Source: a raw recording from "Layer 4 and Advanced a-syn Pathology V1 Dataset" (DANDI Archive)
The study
Alpha-synuclein preformed fibrils, which seed Lewy-like aggregates, were injected into mouse primary visual cortex (V1), and neuronal calcium was imaged there in vivo, in layer 4 at 3-6 months and at an advanced stage at 11-13 months after injection.

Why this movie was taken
It is one of many runs collected to follow neuronal activity, here a spontaneous activity run in live Thy1-jRGECO1a mouse 1215, 12 months after injection. The file does not say whether this mouse received fibrils or was a control. Two-photon imaging of jRGECO1a, a red calcium indicator in excitatory neurons that brightens when they fire; it does not label aggregates. Left: fluorescence, fixed contrast. Right: same field, dF/F above each pixel's 30th percentile in this clip, 0% (black) to +37% (white); fine speckle is noise, embossed edges are tissue motion. 150 frames, 0 to 59.6 s, about 0.4 s each (four raw 10 Hz frames averaged), from raw frames 1738-2337 of 3000. Frames were rigidly aligned and smoothed in space and time, so brief events are blurred; bleaching was not corrected. Spatial scale not recorded; the view may be rotated or mirrored. The excerpt was not chosen for content and may be uneventful.

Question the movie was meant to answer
What spontaneous calcium activity, if any, occurs in this field, where and when?

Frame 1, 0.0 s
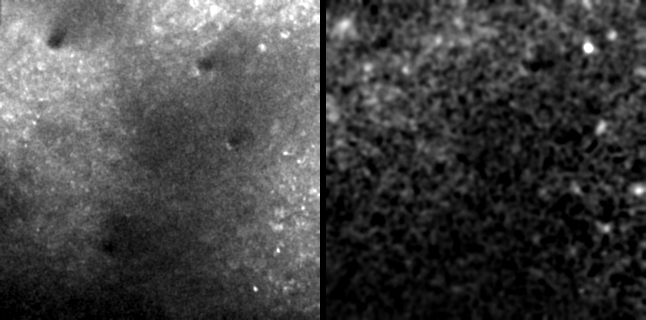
This is living visual cortex, where excitatory neurons carry jRGECO1a under the Thy1 promoter. When a neuron fires, voltage-gated channels admit calcium, the indicator binds it and brightens within tens of milliseconds, then fades as pumps and buffers clear the ion. In Thy1-jRGECO1a lines half of the signal is lost in roughly 0.1 to 0.2 s under anaesthesia [PMC6181368], so a site that stays bright for seconds probably needs repeated spikes. With no stimulus, activity arises from recurrent cortical circuits, thalamic input and arousal. Fibril-seeded alpha-synuclein aggregates could disturb that firing by impairing synapses or losing cells, but this mouse's treatment is unknown and aggregates are unlabelled, so the clip can only report activity.

Neuropil, the mesh of dendrites and axons, supplies most of the diffuse fluorescence, and few cell bodies stand out clearly. Blood vessels, which lack indicator, probably form the dark pits and some of the surrounding shadow. The small bright grains along the upper and right margins may be indicator trapped in lysosomes, which glows without responding to calcium [PMC4846379], or neurites, small somata or lipofuscin.

At this moment activity looks sparse: a few compact sites on the right side, the strongest near the upper right, sit well above baseline, and one near the upper left is weaker. The upper-left neuropil is mildly raised, perhaps from low-level shared activity, although uncorrected bleaching would also lift the first frame. Most of the field is near baseline.

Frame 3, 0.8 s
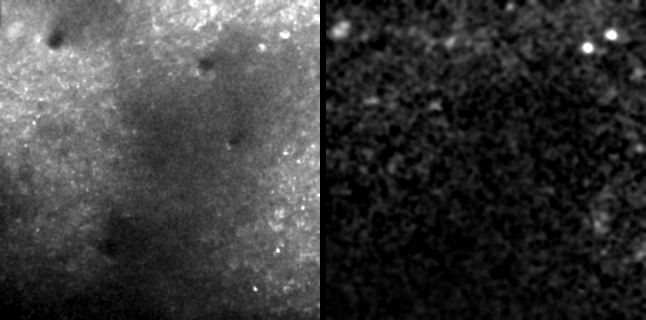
A second neuron or process beside the persistently active upper-right site is now loading calcium. Its jRGECO1a signal climbs from weak to as bright as its neighbour by 0.8 s, and it also stands out more in the raw fluorescence. The neighbour stays high throughout, which suggests repeated spikes or slow clearance rather than one brief spike. The later rise argues against simple tissue motion, which should shift both together. They could share input or be parts of one cell, but one overlap cannot establish either.

At the upper left a second lobe brightens just beside the first site, which itself fades slightly, so two neighbouring cells or processes are probably active in turn rather than one soma growing brighter. Meanwhile, several right-side sites fade within 0.4 to 0.8 s, as expected if calcium is being cleared, though drift in focus could contribute.

The left neuropil falls back toward baseline. That fits the end of a weak shared episode, but fast bleaching or the noisier first frame could also explain it.

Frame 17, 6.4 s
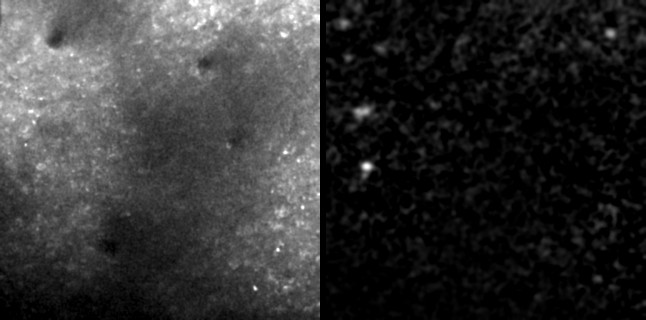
Activity passes among a few scattered neurons or processes, each probably driven by a short burst of spikes. The two upper-right sites part company: the one that lit up second loses more than half of its signal by 1.6 s, while the other is still strong and fades only over the next second. The second then reactivates alone, brightest at 4.0 to 4.4 s, when its neighbour is silent, so the two are probably different cells.

A site in the upper left-centre, faint before, brightens sharply by 2.8 s, stays high at 3.6 s and is nearly gone by 5.6 s. A lower-right site rises from 1.2 s as one of a tight cluster of spots, peaks at 3.6 to 4.0 s and fades similarly. Such multi-second events suggest several spikes summing. At 3.6 s the upper neuropil also rises weakly, perhaps from shared input, though a small focus shift could do this.

After near-quiet at 5.6 s, two left-side sites are active at 6.4 s. Vessels hold position throughout, so gross lateral motion is an unlikely cause.

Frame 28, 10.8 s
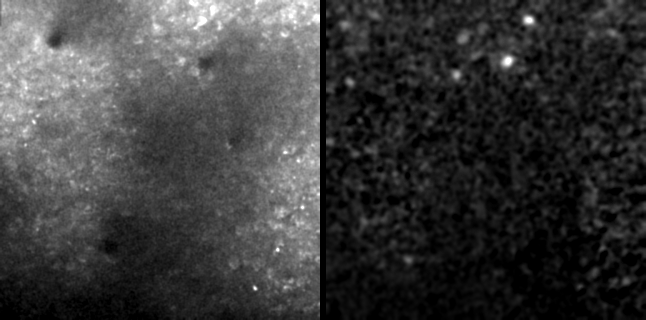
Small, separate groups of neurons or processes keep taking turns, and some fire again after a short pause. Both upper-right cells active in the opening seconds fire again weakly: one peaks at 7.2 s, the other at 6.4 and 8.0 s, at unchanged positions. The two left-side sites clear most of their calcium by 7.2 to 8.0 s. The lower one then brightens at the same spot at 8.4 to 8.8 s and weakens by 9.2 s, so it probably fired a second burst. A site at the lower-right margin builds from 8.0 s and peaks at 8.8 s, and the upper-left site follows at 9.2 s. This staggered timing suggests separate bursts rather than one synchronous volley.

Near the upper vessel, two compact sites appear by 10.4 s and stay strong at 10.8 s, joined by fainter neighbours. They may share local input.

The diffuse signal rises at 8.8 s, drops at 10.0 s and rises again at 10.8 s. Fluctuating neuropil activity could do this. Embossed texture at lower right at 10.8 s shows slight tissue motion, but the fine grains there keep their contrast, so motion is unlikely to explain the whole swing. The two strong sites were already rising when the background was low, favouring real calcium entry there.

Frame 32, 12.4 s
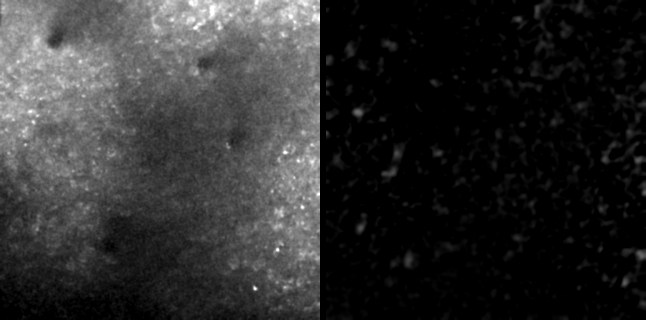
The active set turns over within about a second. The two sites near the upper vessel lose most of their calcium signal by 11.2 s, just as a fainter neighbour reaches its peak. This neighbour stays bright at 11.6 s, then fades. The staggered timing suggests separate bursts, perhaps with shared local input. A left-margin site active at 8.8 s fires again at 11.2 to 11.6 s. New sites join it: one at the upper left, below and to the side of the spot that fired at 9.2 s, and one at the lower right. Both weaken by 12.0 s, so fresh cells or processes are probably being recruited.

Diffuse fluorescence peaks at 11.2 s and then falls by about a tenth by 12.4 to 12.8 s, by a similar fraction almost everywhere. The fine grains keep their contrast and the vessels are no darker relative to their surroundings, so an axial shift is not a good explanation. A fall in shared neuropil activity fits; a field-wide change in the light reaching or leaving the tissue could also do it. In mouse V1, stimulus-independent neuropil signals are coherent over at least 200 micrometres [PMC5519560]. The left-side grain that emerges at 12.4 s is weak. A weak elongated left-centre patch persists from 11.6 s, possibly an active process.

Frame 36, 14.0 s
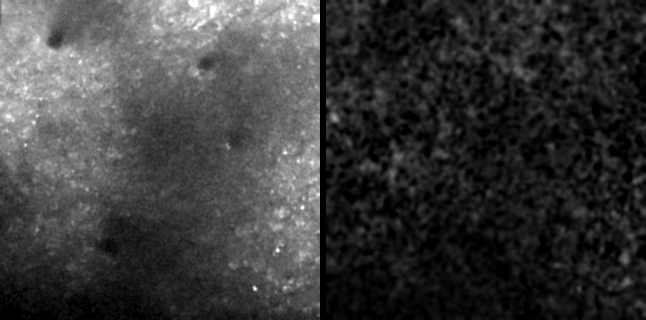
Diffuse activity recovers while neurons stay nearly quiet. Diffuse jRGECO1a fluorescence bottoms out at 12.8 s and rises by some 7 to 8% across nearly the whole field by 13.6 to 14.0 s. Grains and the rounded profiles beside the upper vessel, probably somata, keep the same definition throughout, so tissue returning to focus is an unlikely cause. Shared neuropil activity fits better, perhaps from a small change in arousal or common input, though a field-wide change in the light itself cannot be excluded. It is not a volley of cell bodies, since hardly any compact site rises with it.

One left-centre neuron or process probably fires a short burst. Its signal is weak while the background is lowest, stands out at 13.2 to 13.6 s, then fades by 14.0 s although the background stays raised, so calcium clearance explains its fall better than returning dimness. A left-margin site appears at 13.6 s and strengthens slightly at 14.0 s, at the spot that was briefly raised at 5.2 to 5.6 s, so it may be an active cell firing again.

The left-side grain seen at 12.4 s is gone by 13.2 s. The elongated patch nearly vanishes, then returns with the background, which weakens its reading as a continuously active process.

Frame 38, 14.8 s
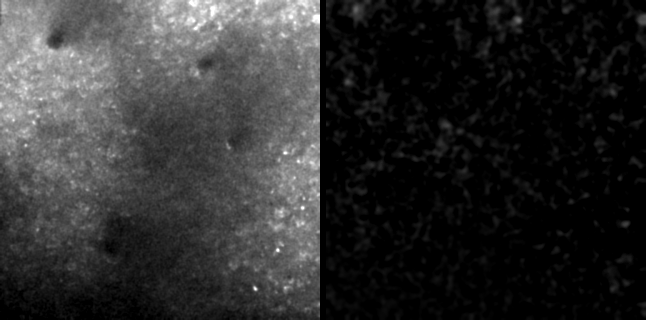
The shared rise ends within a second: diffuse jRGECO1a signal falls by about 5% across nearly the whole field by 14.8 s. The fall is similar in bright and shadowed tissue, the grains keep their contrast and the vessels do not darken more than their surroundings, so this again looks unlike a focus shift. Fading neuropil activity is a reasonable reading, though a field-wide change in light is not excluded. One profile beside the upper vessel does dim a little more than its surroundings, which could be a cell losing calcium or a very small shift.

The left-margin site falls to near background by 14.4 to 14.8 s. It rose and fell with the diffuse signal, so this episode alone is weak evidence of an active cell. The elongated left-centre patch also fades.

Against this falling background, small sites along the upper edge and a weak one near the centre stand out by 14.8 s. They are too faint to separate modest calcium entry from noise. No strong burst is visible.

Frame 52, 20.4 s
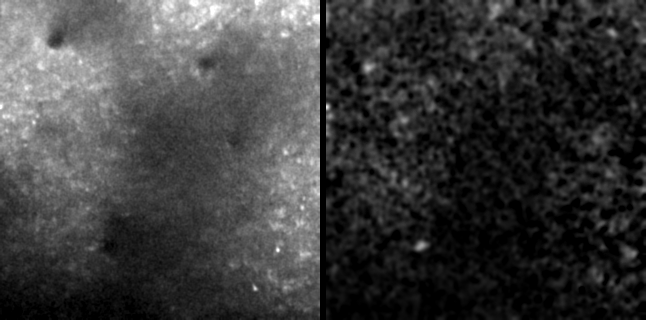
Sparse activity continues, with different neurons or processes probably taking brief turns. A weak upper-right site is raised at 15.6 s and gone by 16.8 s. A left-side site is faint at 17.6 s, peaks at 18.0 s while its surroundings are dark, and is lost by 19.2 s. This is the spot that fired at 6.4 and 8.8 s, so the isolated rise and fall is probably another short burst by the same cell or process. A site just below the upper-left vessel appears at 19.6 s and is bright at 20.0 to 20.4 s. Several lower-right sites also appear at 19.6 s, and one persists, so these cells may be sharing input.

Diffuse jRGECO1a signal rises at 16.8 s and falls by 18.0 to 18.4 s while grains keep their contrast, so shared neuropil activity or a field-wide change in light explains this swing better than a focus shift. The stronger rise at 20.4 s is different: the right-side grains abruptly lose about a fifth of their contrast and the small central vessel blurs, so the tissue really has moved. The compact site that appears then beside the lower vessel is therefore ambiguous: a neuron may be firing, or bright tissue may have moved into the vessel's edge.

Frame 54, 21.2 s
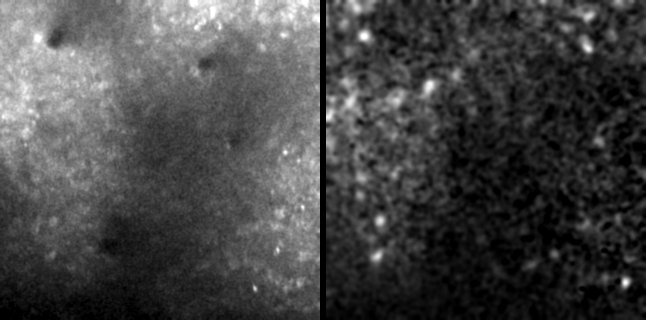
The left-side network probably enters a more collective active phase, the broadest set of near-simultaneous compact events so far. At 20.8 s several sites rise in a diagonal row across the upper left-centre. The strongest brightens further by 21.2 s, while smaller sites on the left weaken. Two lower-left sites, one beside the upper-left vessel and others at upper and lower right are also bright by 21.2 s. Neurons sharing input or a change in arousal could produce such staggered recruitment, with the raised left neuropil reflecting the same drive.

Tissue motion remains a serious alternative: right-side grains sharpen, the upper-left vessel's outline changes, and the site beside it appears abruptly, so it may have moved into focus. The row's growth at fixed positions over two frames, while other sites fade, is harder to explain by motion alone.

The earlier upper-left site is lost by 20.8 s. The ambiguous one beside the lower vessel fades more gradually, which fits calcium clearance or refocusing.

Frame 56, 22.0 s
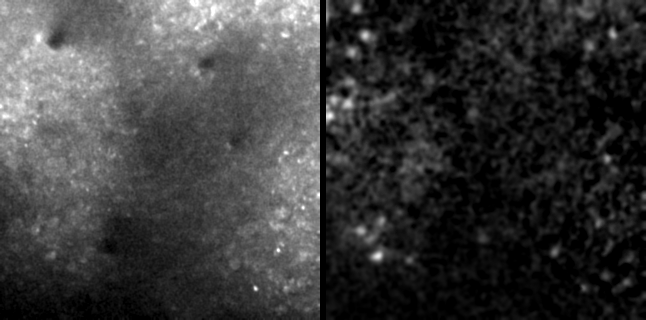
The collective phase on the left is breaking up into small local groups. The diagonal row's jRGECO1a signal drops by roughly a third to a half by 21.6 s and is mostly gone by 22.0 s, while left-margin sites stay bright. That selective loss fits calcium clearance after a short burst, although a focus shift could contribute. The middle site of the row narrows to a faint thin streak by 22.0 s, possibly a neurite.

The lower-left group recruits weaker neighbours at 21.6 s. Its brightest member persists to 22.0 s as another fades, so these cells or processes probably fire for different durations. The site beside the upper-left vessel peaks at 21.6 s and is still raised at 22.0 s, when the grains are back near their usual contrast, and a neighbour joins it, making calcium entry there more plausible than a pass through focus.

The two upper-right spots that opened the clip are also raised through 21.2 to 22.0 s, so they probably join this phase. The left neuropil and the upper- and lower-right sites decline by 22.0 s. Fine texture sharpens as the tissue settles, so the end of the movement may explain part of this broader fall.

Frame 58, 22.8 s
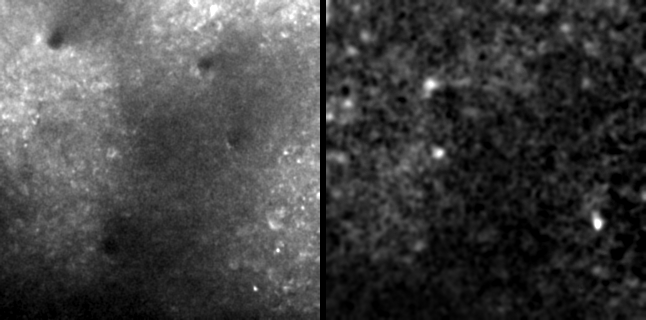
Activity passes from the lower-left group to three separate sites, most likely neurons each firing a short burst. A left-centre cell and a lower-right cell rise first, by 22.4 s, and are strongest at 22.8 s. The left-centre one resolves in the raw fluorescence into a small rounded profile, so it is probably a soma, and it sits where a weaker burst occurred at 13.2 to 13.6 s. The lower-right one matches a brighter rounded or crescent-shaped profile. The third site, in the upper left-centre, is faint at 22.4 s and strong at 22.8 s. It is the brightest member of the diagonal row of 21.2 s, so this is a second burst by the same cell after a pause of about a second. Loose timing across such distances could reflect shared drive, but one coincidence cannot show it.

The lower-left sites lose most of their jRGECO1a signal by 22.4 s while diffuse signal on the left rises slightly, so general dimming does not explain their loss. Calcium clearance fits. The left-margin sites and those near the upper-left vessel fade more slowly.

Grain contrast is back to its usual level by 22.8 s, so the tissue has largely settled. Growth at three fixed spots therefore favours real calcium entry.

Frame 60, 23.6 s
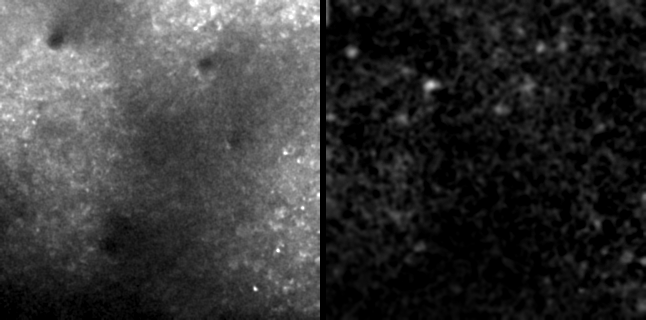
The three cells recruited at 22.8 s are clearing calcium in sequence, so the loose grouping does not spread into a wider volley. The left-centre cell loses about half of its jRGECO1a signal by 23.2 s and nearly all of it by 23.6 s, and the lower-right one follows to a faint signal by 23.6 s. The upper left-centre site, last to rise, peaks at 23.2 s and is still the brightest at 23.6 s. A fall in the order of the rise fits separate short bursts.

Beside the upper-left vessel, one of two neighbouring sites fades by 23.2 s as the other strengthens, so they probably belong to different cells or processes.

Diffuse signal also drops across the field, most on the left, as the collective phase ends. The rounded left-centre and lower-right profiles sink back in the raw fluorescence at the rate of their dF/F signals, while neighbouring grains keep nearly their usual contrast and position. That supports bursting cells whose calcium is cleared over less than a second, though a little residual motion may contribute. Several weak sites emerge around the upper vessel at 23.6 s, possibly new calcium entry or structures moving into focus.

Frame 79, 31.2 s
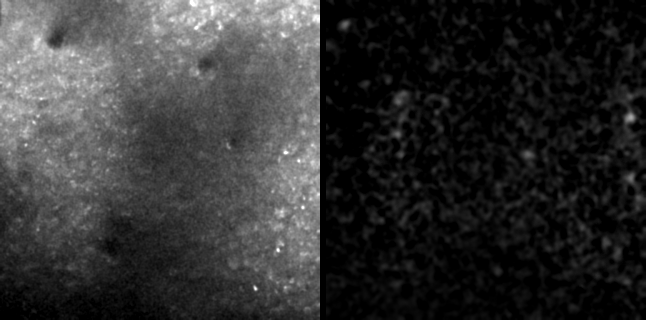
One neuron or process on the lower right fires the most convincing burst of this interval. It has no clear signal at 23.6 s, is near the top of the dF/F range from 24.4 to 25.2 s and appears as a bright compact profile in the raw fluorescence, then loses its dF/F peak by 26.0 s. Nearby bright grains hold their places and brightness, so strong calcium entry and rapid clearance fit better than refocusing. It is the spot that fired at 3.6 to 4.0 s, so an active cell has returned after some 20 s. The abutting cell that fired at 22.8 s stays silent, so the two are probably separate neurons. Meanwhile a left-margin site, at the spot raised at 5.6 and 14.0 s, stays active from 24.4 to 26.4 s, probably through repeated spiking, and a separate site to its right is raised by 27.2 s.

Diffuse jRGECO1a signal is lowest at 28.8 s, with only scattered weak sites, then partly recovers. Reduced shared input could cause this. By 31.2 s a weak left-centre patch, already faint at 30.0 s, has strengthened above smaller spots. It may be a soma or dendrite loading modestly, but the rising background makes this uncertain. Two right-margin sites are also weakly active. No field-wide volley follows the strong burst.

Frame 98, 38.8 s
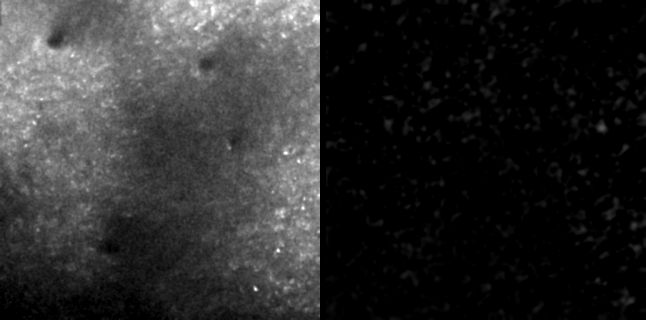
The cell just below the upper-left vessel, the one that fired at 20.0 s, takes over the activity and probably fires twice. It is bright at 33.6 s, lost at 35.2 s and bright again at the same spot at 36.4 s, when most of the field is dim. Its rounded raw profile brightens both times and grains keep their contrast, so repeated bursts with calcium clearance between them fit better than passes through focus. A weaker neighbour, closer to the vessel, is raised at 36.0 s and again at 37.6 to 38.0 s, after the first has fallen silent, so the two probably belong to different cells. A cell nearer the upper-left corner also flickers at 31.2 to 31.6, 33.2 and 36.4 s, perhaps sharing some input with them. Two adjacent left-margin sites follow at 37.2 to 37.6 s.

Earlier, the lower of two weak left-centre sites peaks at 32.4 s, then fades while diffuse signal remains, which makes modest calcium entry there more credible.

By 38.8 s almost every site is quiet and diffuse jRGECO1a signal is low. Reduced shared activity or cumulative bleaching could explain that dimness.

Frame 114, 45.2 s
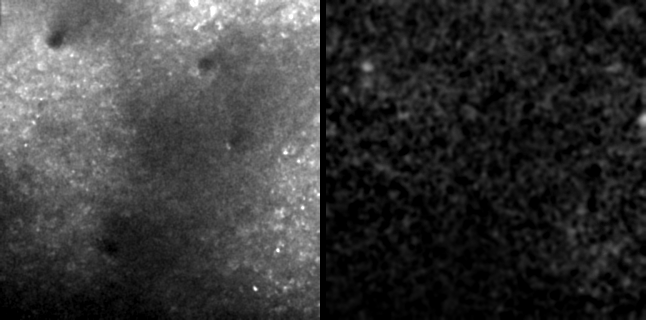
Activity stays sparse after the lull, with single neurons or small groups probably firing weak, brief bursts in turn. A left-side cluster appears faintly at 40.0 s, strengthens slightly by 40.8 s while most of the field is dark, and is gone by 42.0 s. Such local loading fits a few neighbouring cells or processes sharing input. Weak sites near the upper-left corner and lower-right margin stand out at 42.0 s, then fade by 43.2 s. One left-side site is compact at 44.0 s but lost by 45.2 s, when the cell below the upper-left vessel that burst at 33.6 and 36.4 s becomes active again, with a fainter neighbour below it.

Diffuse jRGECO1a signal rises near 41.6 to 42.0 s, dips, then rises more broadly by 45.2 s. This recovery weakens bleaching as the main explanation for the dimness at 38.8 s. The grains keep their contrast through both rises, so shared neuropil activity, or a field-wide change in light, is likelier than axial movement. The bright right-margin site at 45.2 s is uncertain because a slight sideways shift could bring bright material into view at that edge.

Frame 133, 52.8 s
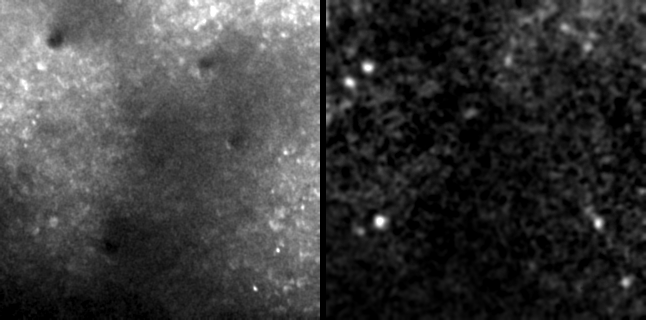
The neuron below the upper-left vessel enters the longest sustained activity seen so far. Its signal at 45.2 s is gone by 46.4 to 46.8 s, returns at 47.6 s, and stays high to 52.8 s, with partial dips near 49.6 and 52.0 s. A rounded raw profile suggests a soma. Because it stays bright while diffuse jRGECO1a signal falls and rises, and while grains keep their contrast, repeated spiking is likelier than background drift or a lasting focus change. It is also the spot that burst at 33.6 and 36.4 s, so this cell is unusually active.

Other sites are briefer. One at the upper margin is bright at 46.4 to 46.8 s and nearly lost by 47.6 s; another, at the corner edge, could be an edge artefact. A site beside the upper vessel peaks at 47.2 s, fires more strongly at 51.6 to 52.0 s and is mostly cleared by 52.8 s, probably two bursts.

From 51.6 to 52.8 s other cells come on in a staggered way: a close neighbour of the sustained cell first, then a lower-left pair and two lower-right sites. Shared drive is possible. Left-side texture softens slightly at 52.8 s, so tissue movement may be beginning, but most of these sites rose before it.

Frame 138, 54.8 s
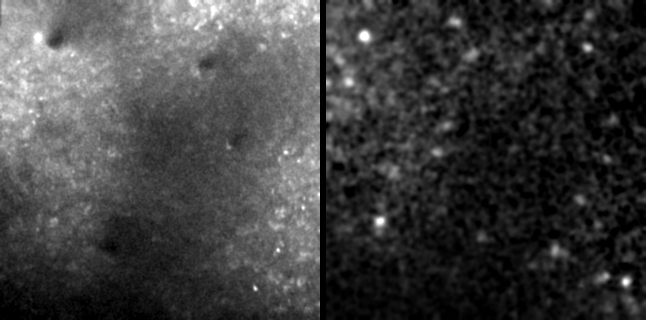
The cell below the upper-left vessel ends its sustained activity, dimming by 53.2 s and lost by 53.6 s. Its close neighbour fades with it but is bright again at the same spot by 54.8 s, so the two probably belong to different cells. Calcium clearance fits, but embossed texture and bright edges at 53.6 to 54.0 s show tissue motion that may hasten the loss.

The stronger lower-left site stays bright throughout and dims only slightly. Its persistence through this motion makes repeated spiking there likelier than the brief refocusing I considered at 52.8 s.

A new burst probably begins beside the upper-left vessel. That site is faint at 54.4 s and near the top of the range at 54.8 s, with a matching bright rounded profile, as the left neuropil rises modestly. Shared input could drive both, though refocusing at the vessel edge remains possible. At lower right, one site fades while another returns by 54.4 s with weaker neighbours, probably local recruitment.

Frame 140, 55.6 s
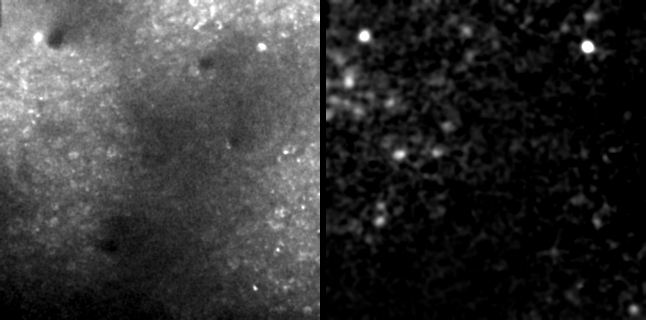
A second collective phase reaches its height, with about twenty compact sites active at 55.2 s, at least as many as at 21.2 s. Most lie on the left. The tissue moved at 53.6 to 54.0 s, but fine grains have regained nearly all their contrast by 55.2 s, so recruitment of neurons and processes fits better than motion. A shift in arousal or shared input could drive it.

A neuron at the upper right, most likely a soma, fires its strongest burst. Its jRGECO1a signal is modest at 54.8 s and at the top of the dF/F range by 55.2 to 55.6 s, when a bright round profile stands out in the raw fluorescence. The signal climbs while the surrounding tissue dims, so summed calcium from several spikes fits better than refocusing. It is the spot that was brightest in the first frame of the clip.

The cell beside the upper-left vessel, at the spot that fired at 21.2 to 22.0 s, stays near the top of the range throughout, which suggests continued spiking. At left-centre, one site rises from 55.2 to 55.6 s as a close neighbour peaks and fades, so they are probably different cells. The lower-left site finally weakens, as calcium clearance would predict.

The lower-right group is mostly lost by 55.2 s, and diffuse signal falls across the right and lower field, perhaps with weaker shared activity.

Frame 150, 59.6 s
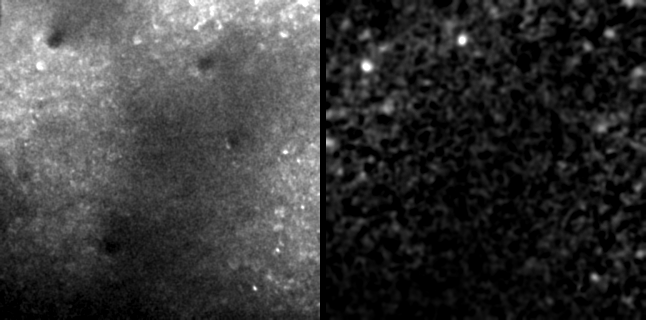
Two neighbouring upper-right neurons fire in overlapping succession, and they are the same pair of spots that was active in the opening seconds. The first, at its peak at 55.6 s, stays near saturation to 57.2 s, weakens by 57.6 s and is mostly lost by 58.4 s. Its neighbour is faint at 56.4 s, very bright from 57.2 to 58.8 s and much weaker by 59.6 s, with a rounded raw profile that suggests a soma. It stays bright as diffuse jRGECO1a signal falls, favouring sustained spiking over a focus shift. In the opening seconds, too, the same member led and the other followed. Shared local drive could explain that, but two sequences do not show that one excites the other.

The collective phase of 55.2 s thins out. The cell beside the upper-left vessel fades to a weak signal by 56.8 s. The cell below that vessel, which was active for five seconds until 52.8 s, returns at 58.8 s and is strong by 59.6 s. An upper left-centre site is bright at 56.8 to 57.6 s and again at 59.6 s, perhaps two bursts, but its signal follows the background, so refocusing remains possible.

The clip therefore ends with sparse, mostly asynchronous activity, and no clear field-wide neuronal volley.

